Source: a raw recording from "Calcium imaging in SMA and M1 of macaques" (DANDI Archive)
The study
The authors put the calcium indicator GCaMP6f, by AAV, mainly into projection neurons in deep layers of the supplementary motor area (SMA) or primary motor cortex (M1) of four rhesus macaques. They image them through an implanted gradient-index lens with a head-mounted one-photon miniscope while the awake animal rests or reaches to touchscreen targets.

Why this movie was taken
It is one of many recordings, made to compare activity across conditions, areas and cell pairs. This one is SMA of awake female macaque Q, 5 years old, at rest with no task or stimulus. Left: raw fluorescence, mostly out-of-focus glow. Right: same field, dF/F with diffuse background removed (spatial band-pass), above each pixel's 25th percentile in the clip, from 0 (black) to +1.6% (white). GCaMP6f brightens as calcium rises with firing. On the right, active neurons appear as bright spots and fine speckle is noise; tissue movement can outline vessels or steady spots. The 150 frames cover 0 to 29.8 s, about 0.2 s apart, each averaging two raw frames (10 Hz), with pixels binned 4x4. The excerpt was placed around one randomly chosen event from the authors' table. No motion or bleaching correction; scale not recorded; the picture may be rotated or mirrored.

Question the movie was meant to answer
Which SMA neurons, if any, change their calcium signal at rest, when, and how are those changes related between cells?

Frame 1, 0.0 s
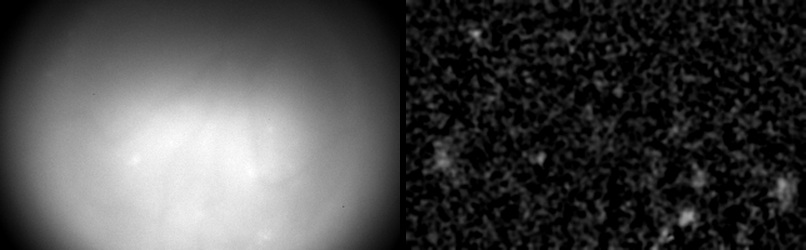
The cells here are mainly deep-layer projection neurons of the supplementary motor area, a medial frontal region that, in other work, helps plan and sequence self-initiated movement. Their long axons carry its output to targets such as motor cortex, striatum and spinal cord. Each spike opens voltage-gated calcium channels; calcium binds GCaMP6f and raises its fluorescence within a few hundred milliseconds at most, then pumps and exchangers clear it, so a short burst should read out as a fast rise and slower fall. With the monkey awake and given no task, the recording asks which neurons still fire, when, and whether they do so together, through shared input or local connections.

At the start a sparse minority stands above baseline. The clearest is a compact, probably single, soma low in the field, with a fainter neighbour nearby and a few weaker, scattered patches elsewhere; the rest is indistinguishable from noise. These cells have probably fired recently, but one frame cannot separate a rising transient from a decaying one, or from a steadily bright cell shifted by brain motion. The broad glow in the raw image pools out-of-focus cells and neuropil, so it cannot be assigned to individual neurons, and silent or weakly labelled cells stay invisible.

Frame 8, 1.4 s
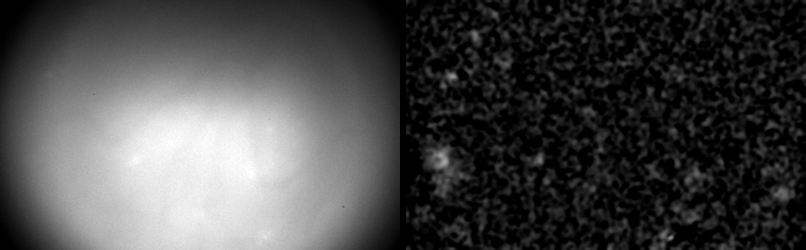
Activity passes from one set of SMA cells to another rather than rising across the field. The source low in the field was in the falling phase of a transient: its GCaMP6f signal loses its bright core within about 0.2 s, as expected when firing slows and pumps and exchangers clear calcium. A broad, weak patch then lingers there through 1.4 s, so sparse firing or a deeper neighbour probably continues. The patch at the far right holds until about 0.6 s and then fades partway.

Meanwhile the patch on the opposite side strengthens. It is diffuse until 0.4 s, has a compact bright core by 0.8 s, peaks near 1.0 s and has begun to ease by 1.4 s within a dimmer surround. Probably one soma began firing and kept going long enough to offset clearance, while the surround is its scattered light, its dendrites or a deeper neighbour.

A rigid brain shift should move every spot together, and the tissue holds nearly still over this second, so these separate time courses favour calcium changes. One fall beside one rise does not show that these cells inhibit each other.

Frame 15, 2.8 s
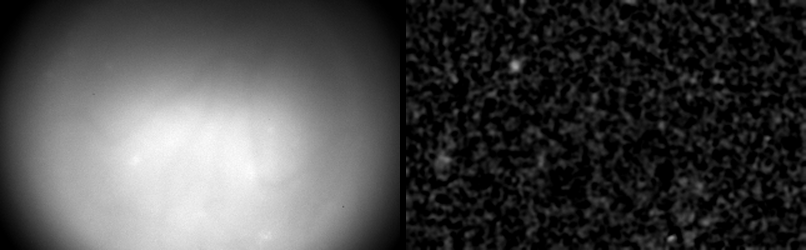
The patch that was rising on one side of the field now runs down, while a separate neuron switches on. The patch's GCaMP6f signal stays high, with some flicker, until about 2.2 s, then falls to a faint remnant by 2.8 s. Its core and surround fade together, which fits light and dendrites from one cell but could also be neighbours sharing input. The fall is slower than the low source's first drop, so firing probably tapered off rather than stopping at once. The far-right patch also sinks into noise.

A compact, probably single soma higher in the field emerges weakly at 2.2 s, holds that level to 2.6 s and is clearly bright at 2.8 s, probably because a few early spikes are followed by a burst whose calcium entry outpaces clearance. The small spot between the two regions flickers where the raw image holds a steadily bright spot, so slight tissue motion could explain it. One such succession does not show that the fading cells drove the new one.

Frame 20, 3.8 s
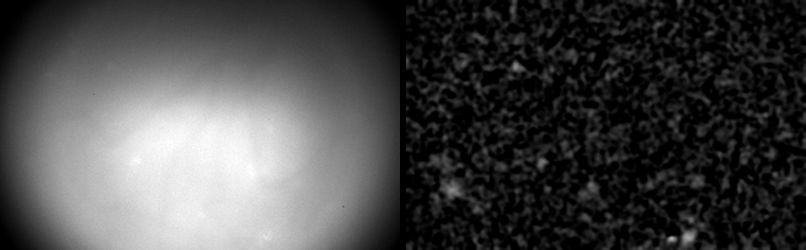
Two well-separated SMA neurons now have overlapping transients. The upper soma's GCaMP6f signal peaks at 3.0 s, then falls to a faint remnant by 3.8 s. This fast rise and slower fall fit a brief burst, with clearance overtaking calcium entry once firing slowed.

At the low edge of the field, a cell barely above background at 2.8 s jumps by 3.0 s, is strongest around 3.2 s and remains bright at 3.8 s, so some firing probably continues. It lies clearly below the source that was fading there at the start, so it is probably a different neuron. Its halo may be scattered light or dendrites. The small spot beside it coincides with a steadily bright raw spot, so motion could contribute there, but not easily to the larger neighbour's sustained rise.

The upper cell began weakly about half a second earlier, but the two strong rises fall within 0.2 s of each other; shared input or chance could explain that. Near the earlier fading patch, a separate diffuse source starts at 3.6 s and is strong by 3.8 s, well above the noise, probably another cell or small group starting to fire.

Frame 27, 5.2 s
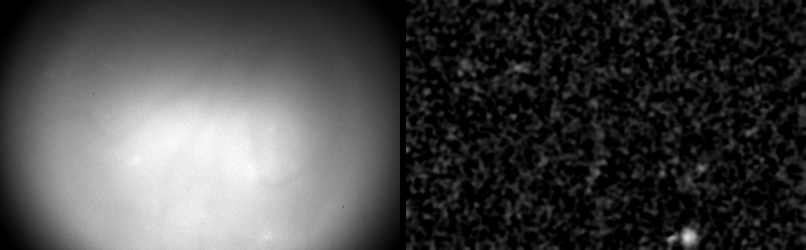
Both recently active SMA neurons fire again, each on its own schedule. The upper soma is only a faint remnant until 4.0 s, then its GCaMP6f signal jumps within one 0.2 s step, stays bright at 4.4 s and nears background by 5.2 s. That fast rise and slower fall fit a second brief burst, with calcium cleared once firing stops.

The low cell decays through 4.6 s, then brightens sharply at 5.0 s and stays strong at 5.2 s, so a fresh burst probably adds calcium before the first load is fully cleared. Its small neighbour does not brighten with it, which argues against simple motion and suggests a separate source.

This time the upper cell leads by about 0.8 s, whereas their previous strong rises nearly coincided, so no fixed delay links them. Shared input acting loosely, or chance, remains possible. The diffuse source near the early patch holds at 4.0 s, falls by 4.2 s and flickers weakly to about 4.8 s. That is a modest but clear transient of about a second, probably a few spikes in one deep cell or a small group.

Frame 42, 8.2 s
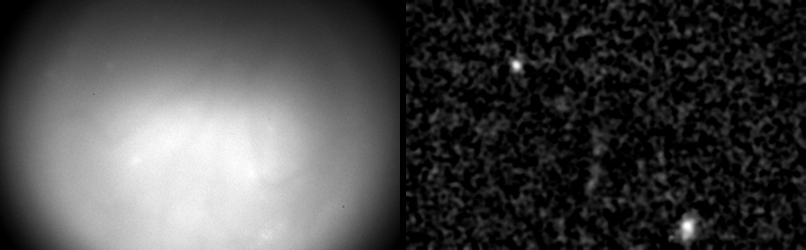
The upper SMA neuron fires in separate bursts rather than continuously. Its GCaMP6f signal stays near background from 5.6 to 6.8 s, jumps at 7.0 s, is dimmer at 7.6 s and bright again at 8.2 s, so fresh spiking probably reloads calcium after partial clearance. On the other side of the field, above the low cell, a further source brightens quickly at 5.4 s and fades over about half a second. That fits a brief transient, although a faint steady raw spot there leaves motion possible.

The low cell's signal falls by 5.6 s to a patchy remnant that lingers to 7.6 s. The strong source at 8.2 s is centred slightly above it, while the upper soma has not moved. That argues against a rigid shift and suggests a closely packed second neuron. Its rise coincides with the upper cell's second burst, which could be shared input or chance.

A curved streak mid-field brightens from about 6.6 s. It fills a dark vessel line in the raw image, with no matching dark edge beside it, so it is more likely a blood change than a shifted edge or a dendrite: fewer light-absorbing red cells in that segment, or a narrower lumen. The patch on a steady raw spot to one side is probably motion.

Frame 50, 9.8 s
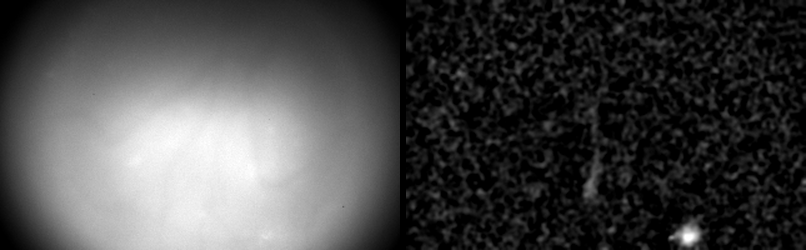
The two active sites part ways: the upper SMA neuron goes quiet while activity low in the field is renewed. The upper soma's GCaMP6f signal decays from 8.4 s, is faint by 8.8 s and is lost in noise by 9.8 s, as expected if firing stopped and pumps and exchangers cleared the calcium.

The low site dims by 8.8 s, then stretches downward at 9.0 s as its lower part brightens. From 9.2 to 9.8 s it stays strong, centred back on the earlier low cell. The upper soma does not shift while still visible, and at 9.0 s both centres are lit at once, so these are probably two closely packed neurons, one fading as the other starts a sustained burst. This renewed firing follows no new upper-cell burst, further weakening the idea of a fixed upper-then-low sequence.

The mid-field streak stays brightest at its lower end and lengthens by 9.8 s without a bright soma. It keeps to the inside of a dark, vessel-like line in the raw image while the tissue on both sides is unchanged. That fits a vessel segment holding fewer light-absorbing red cells, or narrowing, rather than firing.

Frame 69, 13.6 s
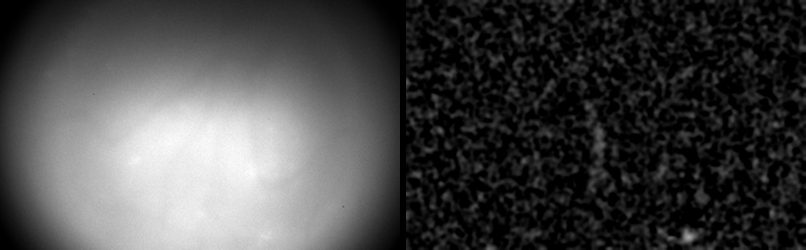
The low SMA neuron carries almost all the visible activity here: it keeps firing, then winds down. Its GCaMP6f signal is still strong at 11.0 s, about two seconds after the burst began, so repeated spiking must have kept replacing the calcium being cleared. It then shrinks and dims from about 11.4 s to a small remnant at 13.6 s. It falls several times more slowly than the upper soma or the low cell's close neighbour did after their bursts, each of which decayed over about a second, so the decline probably reflects tapering firing rather than clearance alone.

The upper soma stays in noise until 12.2 s, then gives a weak transient from about 12.4 to 13.0 s, probably a few spikes. The low cell does not brighten with it and sustained its long burst without it, so their earlier overlaps need not mean a fixed coupling.

The mid-field streak persists while the low cell fades. From about 13 s its bright stretch shifts up the vessel line and the lower part darkens. This movement along a vessel suggests a stretch of lumen poor in red cells being carried along, though a change in calibre is possible.

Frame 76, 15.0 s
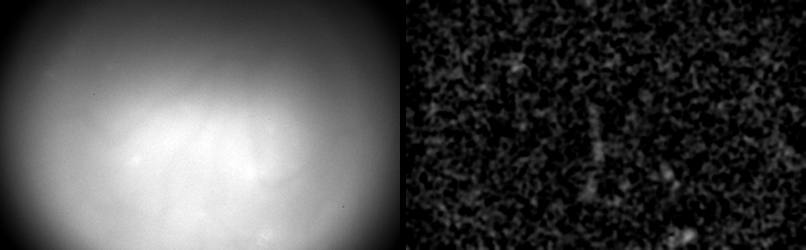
A compact SMA soma high in the field, the upper neuron judging by its unchanged position, fires a brief burst. Its GCaMP6f signal is near background at 14.0 s, jumps at 14.2 s, is weaker by 14.6 s and a faint remnant by 15.0 s. This fast rise and slower fall fit a few spikes followed by calcium clearance. A faint steady raw spot marks this soma, but it brightens in place without shifting, so motion is an unlikely cause.

The low cell does not finish winding down: it holds a modest, flickering signal throughout, probably from sparse continued firing. With no clear low-cell onset around the upper burst, these two show no obvious coupling here.

Along the mid-field vessel the upper stretch stays bright while the lower part is dark until about 14.8 s and then brightens again. One stretch of lumen can hold few red cells while the next is full, which fits blood moving in packets better than a tissue shift. The patch beside the steady raw spot at 15.0 s is probably slight motion.

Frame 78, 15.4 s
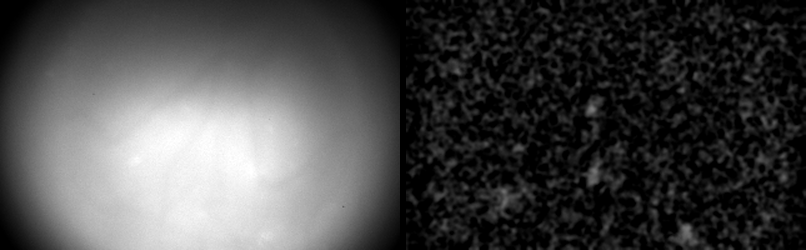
A diffuse source on the side of the field away from the low cell begins to rise, possibly as a new SMA neuron or small group starts firing. Its GCaMP6f signal is indistinguishable from noise at 15.0 and 15.2 s, then forms a broad, weak patch with a slightly brighter core at 15.4 s. No steady bright raw spot lies there, so motion is a less likely cause. The breadth fits a deep, scattered soma with its dendrites, or several neighbours, but one frame cannot establish a transient.

The upper soma's remnant is gone by 15.2 s, completing its brief transient. The low cell itself keeps fading slowly. The brightening at 15.2 s belongs to its compact neighbour just above, where the strong burst at 8.2 s was centred. It rises in one step and is dimmer by 15.4 s, as a small burst would be, without the upper soma.

The bright streak in the mid-field vessel breaks into two patches at 15.4 s, and the lower one has moved up the line, leaving a dark stretch behind. The low cells do not shift with it. Red cells probably follow a clear stretch along the lumen, so this is blood rather than a shared burst.

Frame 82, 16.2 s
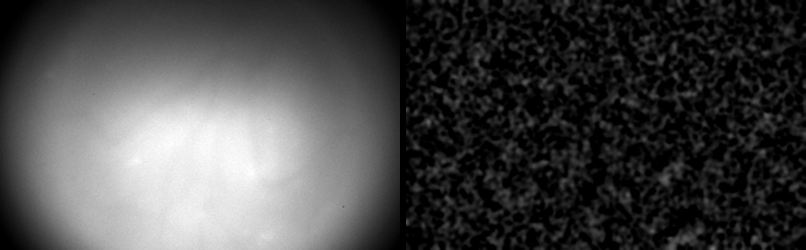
The visible SMA population falls nearly silent, leaving almost no neuron clearly above baseline by 16.0 s. The diffuse source that began rising at 15.4 s gains a brighter, more compact core at 15.6 s, is a faint patch by 15.8 s and is lost in noise at 16.0 s. That course fits a weak, brief transient, probably a few spikes in one deep cell or a small group, followed by calcium clearance.

The low cell and its neighbour also fade. The low cell's GCaMP6f signal declines gradually, with no sudden stop, and remains as a broad, weak patch at 16.2 s, so a trickle of spikes or slow final clearance is possible.

The mid-field vessel darkens in order along its length, lower part by about 15.6 s, middle by 16.0 s and most of the line by 16.2 s, while tissue on either side hardly changes. A front travelling along the lumen fits red cells refilling a vessel that had been short of them. In mouse cortex brief flow stalls in capillaries are common and mostly last under 8 s (PMC10495839); whether this was a stall is a guess. The streak's loss is therefore separate from the neurons' fading and is not evidence that they were silenced together.

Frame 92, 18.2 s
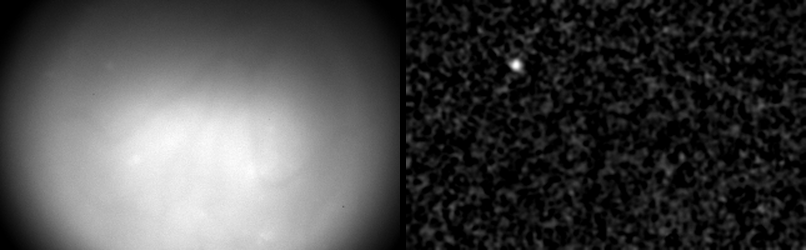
A single compact SMA soma high in the field breaks a near-silence of a little under two seconds with a strong burst. Its position matches the upper neuron seen earlier. After at most a faint hint at 17.6 s, its GCaMP6f signal is in noise at 17.8 s and intense at 18.0 and 18.2 s, so calcium entry outpaced clearance within one 0.2 s step, as expected for several closely spaced spikes. Its raw spot brightens too. Neighbouring steady spots do not jump with it, so tissue motion is an unlikely cause.

The weak patches at and above the low site fade further without becoming a burst, and the low cell's last trace sinks toward noise by about 18 s. It does not brighten with the upper burst, so the upper soma can fire strongly without visible low-cell activity, again arguing against a fixed coupling. The quiet means only that few cells fired enough to detect; sparse single spikes could be hidden in noise.

The mid-field vessel stays uniformly dark, so it probably remains filled with red cells.

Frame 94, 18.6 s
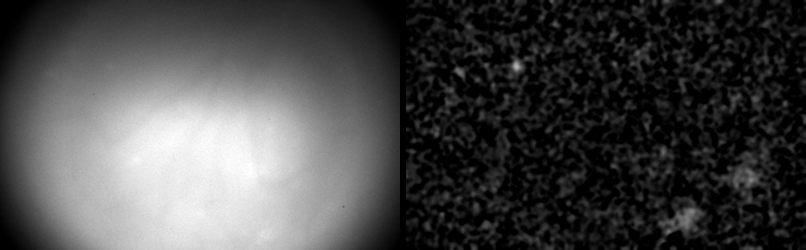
Activity appears at other sites after one SMA neuron fires, as two broad sources low in the field begin to rise while the upper soma winds down. The upper soma's GCaMP6f signal dims at 18.4 s and again at 18.6 s without moving, and its faint raw spot fades too. That fits a brief burst whose calcium is now being cleared.

Low in the field, a weak patch at 18.4 s is brighter and wider at 18.6 s. It is centred above both compact low cells, on the place where the first source of the recording was fading, and the low cell itself stays in noise. A third, deeper cell or small group there is the likely source, although a steady raw spot at the patch's edge means motion could contribute. A second patch, farther toward the side of the field, appears only at 18.6 s, with no steady raw spot there. Both are diffuse, as expected of deep, scattered somata and dendrites, or of small groups of neighbours.

The diffuse low source follows the upper soma's onset by about 0.4 s. One such succession could be loosely shared input or chance, and the two rising patches still need to develop into clear transients.

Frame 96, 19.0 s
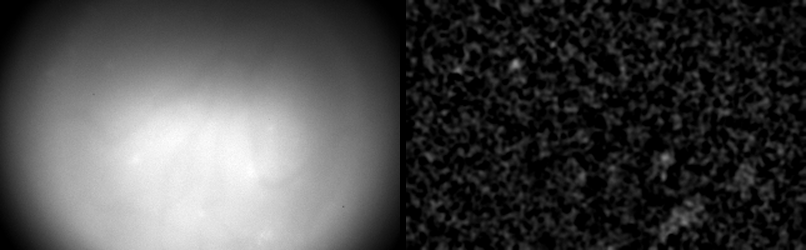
The two broad sources that were rising at 18.6 s do not build into strong bursts. The one farther toward the side loses GCaMP6f signal at 18.8 s and is weak by 19.0 s, so probably only a few spikes loaded it with calcium before clearance took over. The diffuse low source dims only modestly and stays broad, which suggests sparse continuing firing or slower clearance from several overlapping cells and dendrites. Their near-simultaneous rise but different decays argue against one shared tissue movement, and fit separate sources that may have received some common input.

The upper soma dims slightly and holds a weak, compact signal, the slow tail of its burst, perhaps prolonged by occasional spikes.

A patch appears mid-field at 18.8 s and tightens by 19.0 s. It lies beside a steady raw spot where patches have brightened before, well away from the vessel that carried the streak, and the tissue is shifting slightly now, so motion is likelier than a new neuron firing.

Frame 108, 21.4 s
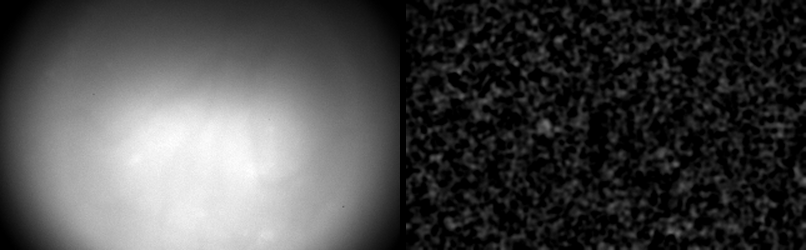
The upper SMA neuron fires again before its previous calcium load has cleared, then goes quiet. Its compact GCaMP6f signal brightens from a weak remnant at 19.0 s to a peak near 19.4–19.6 s, weakens through 19.8 and 20.2 s, and is lost in noise by 20.6 s. A few added spikes probably account for this smaller second rise.

The diffuse source above the low cells meanwhile contracts and fades to near noise by 20.2 s without brightening when the upper soma does, so these two again show no tight coupling.

By 21.0 s no neuron stands clearly above baseline. At 21.2 and 21.4 s the low pair shows a faint, broad flicker, too weak to call a burst. At 21.4 s a weak, compact source appears between the upper soma and mid-field, with no steady raw spot there. It may be another neuron starting to fire, but one frame cannot establish a transient. The patch beside the steady mid-field raw spot comes and goes, still best explained by tissue motion.

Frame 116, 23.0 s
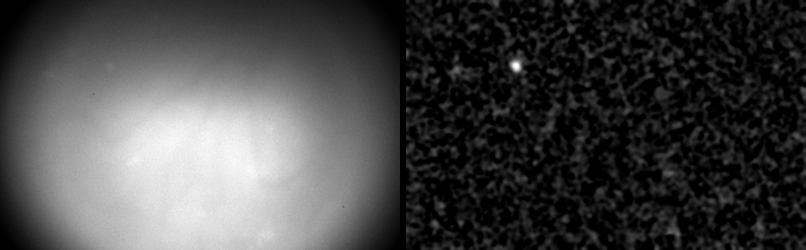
A compact SMA soma high in the field, the upper neuron by position, breaks another near-silence with an abrupt burst. Its GCaMP6f signal cannot be told from noise through 22.8 s and is intense at 23.0 s, so calcium entry outran clearance within a single 0.2 s step, probably through several closely spaced spikes. Its spot also brightens in the raw image, and no vessel edge or other site jumps with it, so this is very unlikely to be motion.

The weak source seen at 21.4 s fades unevenly through 22.0 s and is near noise by 22.2 s. A clear onset and a fall over less than a second fit a weak transient, probably a few spikes in one cell.

The low cells show no transient before or with this burst, so the upper neuron again fires without visible partners. Whether the diffuse source above them follows, as it did after the 18 s burst, remains to be seen.

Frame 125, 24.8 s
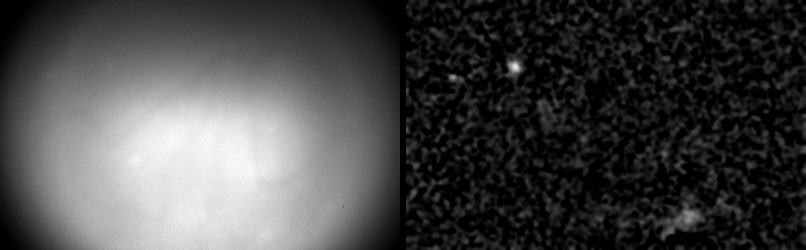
The upper SMA neuron fires a second separate burst, this time with activity at other sites. Its GCaMP6f signal from the 23.0 s burst drops by 23.2 s, is weaker at 23.6 s and nears noise by about 24.2 s, so its calcium is largely cleared before a fresh jump at 24.6 s. The low sites do not follow the first burst within its decay, which weakens the idea of a regular upper-then-low sequence.

The diffuse source above the two compact low cells, where a broad patch rose at 18.6 s, brightens at 24.6 s and is stronger at 24.8 s, while the low cell stays in noise. A second diffuse source, between the upper soma and mid-field, appears at 24.6 s and is already dimming. All three begin within about 0.2 s, which fits loosely shared input or chance, with no resolvable order. The crescent on the steady low raw spot, already visible at 24.4 s, is probably motion.

A small source near the upper soma also appears, but a steady raw spot there makes motion likely. Mid-field, a compact source rises at 23.4 s and is gone by 24.0 s, away from any steady raw spot, so it may be a few spikes in another cell.

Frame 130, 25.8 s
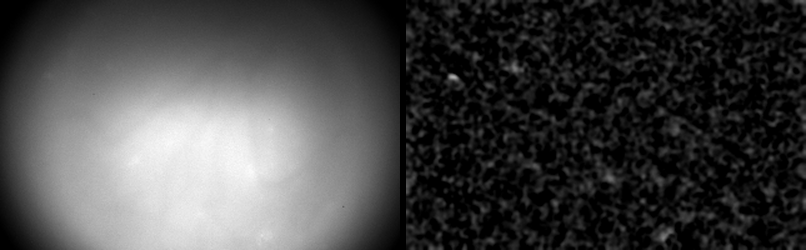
The shared activity of the upper neuron and the diffuse low source breaks up as each clears its calcium on a different course. The upper soma's GCaMP6f signal stays bright at 25.0 s, weakens through 25.2 and 25.4 s and is a faint remnant by 25.8 s, as expected once a brief burst stops. The low patch dims by 25.4 s, partly brightens at 25.6 s and is weak again at 25.8 s, so a few extra spikes are possible, though this may be only flicker. Their overlap therefore remains no more than a hint of shared input.

A compact source toward the side of the field appears at 25.2 s and fades only partway by 25.8 s. A few spikes could do this, but it sits on a steady raw spot while the tissue is displaced, so motion is likelier.

The small source near the upper soma keeps brightening while that soma fades. Its sharp-edged shape on a raw spot, and a rise that follows the slow drift of the tissue, favour slight displacement over firing, as for the crescent persisting near the low cells.

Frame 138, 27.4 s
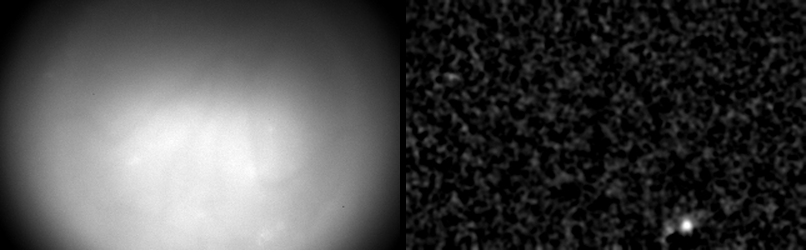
A compact low SMA neuron fires abruptly out of a near-quiet field. It is centred just above the low cell that sustained the long burst after 9 s, on the place of the 8.2 s burst, so it is probably that close neighbour firing again. Its GCaMP6f signal is barely above noise at 27.2 s and intense and compact at 27.4 s, so several closely spaced spikes probably drove calcium entry past clearance within one 0.2 s step. A dim halo around the soma may be scattered light or dendrites. The crescent on the neighbouring steady raw spot was present beforehand and does not jump with it, so motion is an unlikely cause.

The upper soma is near noise from 26.0 s and shows no new burst, so this low neuron fires strongly without it. The diffuse source between the upper soma and mid-field brightens again at 26.6 s, weakens at 26.8 s and is faint by 27.2 s. Its return at the same place as at 24.6 s supports a few spikes in a deep cell.

The sharp-edged source near the upper soma fades slowly, still probably tissue displacement.

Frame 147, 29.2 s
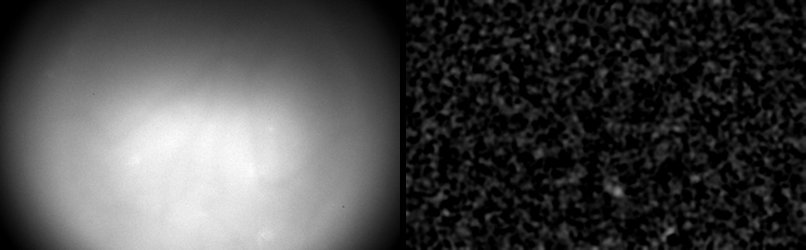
The compact low SMA neuron completes a single brief burst, and a different source begins to rise as its calcium clears. Its GCaMP6f signal is still intense at 27.6 s, weaker at 28.0 s, a small remnant at 28.4 s and close to noise by 29.0 s. That smooth decay, with a time constant near 1 s and no movement, fits firing that stopped soon after onset. It matches the upper soma's decays and contrasts with the slow fall of the neighbouring low cell after its long burst. The crescent beside it outlasts the transient, which supports tissue displacement there and a true calcium event in the cell.

A diffuse source between the low cells and the opposite side of the field is barely above noise at 28.8 s and has a brighter core at 29.2 s. No steady raw spot lies there, and a brief rise came from the same place at 23.4 s, so a few spikes in one deep neuron are possible, though the signal is weak. The brief patch at 28.6 s sits by a steady raw spot, so it is probably motion.

The upper soma stays silent throughout, so this burst ran its whole course without it, more evidence against tight coupling.

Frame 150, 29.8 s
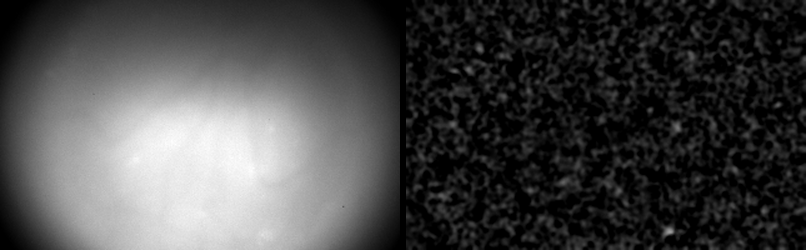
The SMA population ends nearly quiet, with only a weak event running down and an ambiguous one higher in the field. The diffuse source that was rising at 29.2 s loses its bright core by 29.4 s and is faint at 29.6 and 29.8 s. It was at most a few spikes in a deep cell whose calcium was then cleared, and never became a strong burst.

As it fades, a broad weak patch appears at 29.4 s, tightens at 29.6 s and weakens at 29.8 s. A brief transient is possible, but a steady raw spot lies there, so tissue displacement is too. The crescent on the low raw spot dims at 29.6 s as this source peaks, then brightens, so one rigid shift does not easily explain both.

None of the main neurons fires again. Over the clip, the upper neuron, the low cell and the low cell's close neighbour fire in separate bursts at rest, overlapping sometimes but often bursting alone. The diffuse source above the low pair rose near two upper bursts, at 18.6 and 24.8 s, but not the others. That suggests at most loose shared input. Half a minute cannot measure their correlation.

